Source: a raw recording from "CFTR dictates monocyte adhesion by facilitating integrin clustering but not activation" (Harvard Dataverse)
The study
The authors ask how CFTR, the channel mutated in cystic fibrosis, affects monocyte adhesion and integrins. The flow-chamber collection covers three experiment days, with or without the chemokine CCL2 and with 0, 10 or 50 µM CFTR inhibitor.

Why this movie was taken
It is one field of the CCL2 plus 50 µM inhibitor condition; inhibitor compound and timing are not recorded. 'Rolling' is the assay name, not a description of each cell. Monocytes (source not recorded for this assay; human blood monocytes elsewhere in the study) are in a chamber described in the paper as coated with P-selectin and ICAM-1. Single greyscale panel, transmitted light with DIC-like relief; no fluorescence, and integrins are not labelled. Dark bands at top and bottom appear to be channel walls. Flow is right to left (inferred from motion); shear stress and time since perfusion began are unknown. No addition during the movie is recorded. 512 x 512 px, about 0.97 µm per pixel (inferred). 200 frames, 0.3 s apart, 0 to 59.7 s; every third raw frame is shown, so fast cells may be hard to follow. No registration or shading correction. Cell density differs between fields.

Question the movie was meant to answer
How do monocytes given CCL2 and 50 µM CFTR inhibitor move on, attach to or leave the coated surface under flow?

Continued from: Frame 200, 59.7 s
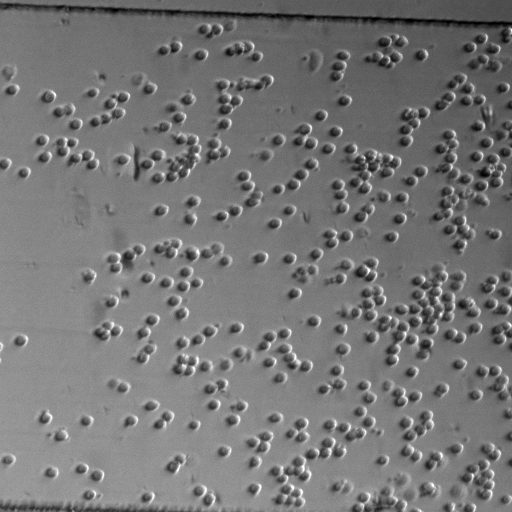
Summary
CCL2-treated monocytes on a P-selectin/ICAM-1 surface balance flow drag against bonds of very different lifetimes. Known biology suggests P-selectin-PSGL-1 supports rolling and activated, clustered integrins on ICAM-1 support arrest; neither is visible here. From 0 to 7.5 s, cells separate into fixed, slowly rolling (about 1-10 µm/s) and released populations. From about 9 s onward, slow or fixed cells act as dams: clumps arriving at tens of µm/s or faster bunch against them, then slip past, often within seconds. Clusters break up abruptly at 16.8-17.4, 49.2-49.8 and 52.5-52.8 s, probably because stacked cells add drag faster than wall bonds. Shed cells are often held again downstream, apparently within 0.3 s at 24.9 s and sometimes on open surface (48.0, 59.4 s). Anchors usually outlast their visitors. Despite constant losses, visible monocytes rise from about 225 to about 385, so capture and delivery exceed release. About 16-31% of the starting cells, depending on how strictly movement is judged, stay in place all minute, including five near the lower wall.

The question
Partly answered. Under CCL2 and 50 µM inhibitor, monocytes show tethering, rolling, long holding, release and apparent recapture. The five lower-wall cells are unmoved at 0, 21.9, 36.0, 50.1 and 59.7 s; the breaks at 17.4 and 52.8 s show release, mostly of cells held within clusters. Other fields from the same day, judged the same way, help. Without CCL2, only about 1-5% of starting cells hold all minute, and 3-8% with inhibitor alone. So CCL2 appears to increase firm holding strongly even with the inhibitor, which fits integrin-ICAM-1 arrest better than long P-selectin holds. Two further CCL2-plus-inhibitor fields gave 16-29% and 42-49%, and one CCL2-only field 37-56%. The inhibitor may lower holding, but its fields overlap the uninhibited one, and density and focus differ. A smaller effect, or incomplete CFTR block, therefore cannot be judged without more CCL2-only fields and the 10 µM dose, normalised for cell delivery.

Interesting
1. Held monocytes repeatedly gather visitors. They may amplify recruitment through L-selectin-PSGL-1 contacts, or merely obstruct. I am confident of the braking, unsure of the cause. Blocking L-selectin and PSGL-1 on cells captured beforehand, lowering cell density, and using inert beads as obstacles would separate these.

2. Neighbouring monocytes under the same flow differ lastingly in grip. This could reflect monocyte subset, CCR2, CFTR, integrin activation or clustering (the step reported to fail without CFTR [PMC13685610]), or micron-scale coating patches. The difference is clear; its source is not. Live labelling with integrin activation and clustering reporters, CD14/CD16 staining and imaging of the coating would test it, as would ICAM-1-free chambers.

3. The five long-held cells show no obvious spreading or crawling over one minute. Arrest may precede outside-in integrin signalling, or inhibition may weaken that step. I am fairly sure of the round shape but have low confidence in any CFTR effect. Longer recordings with controls and interference reflection imaging of the contact area could tell.

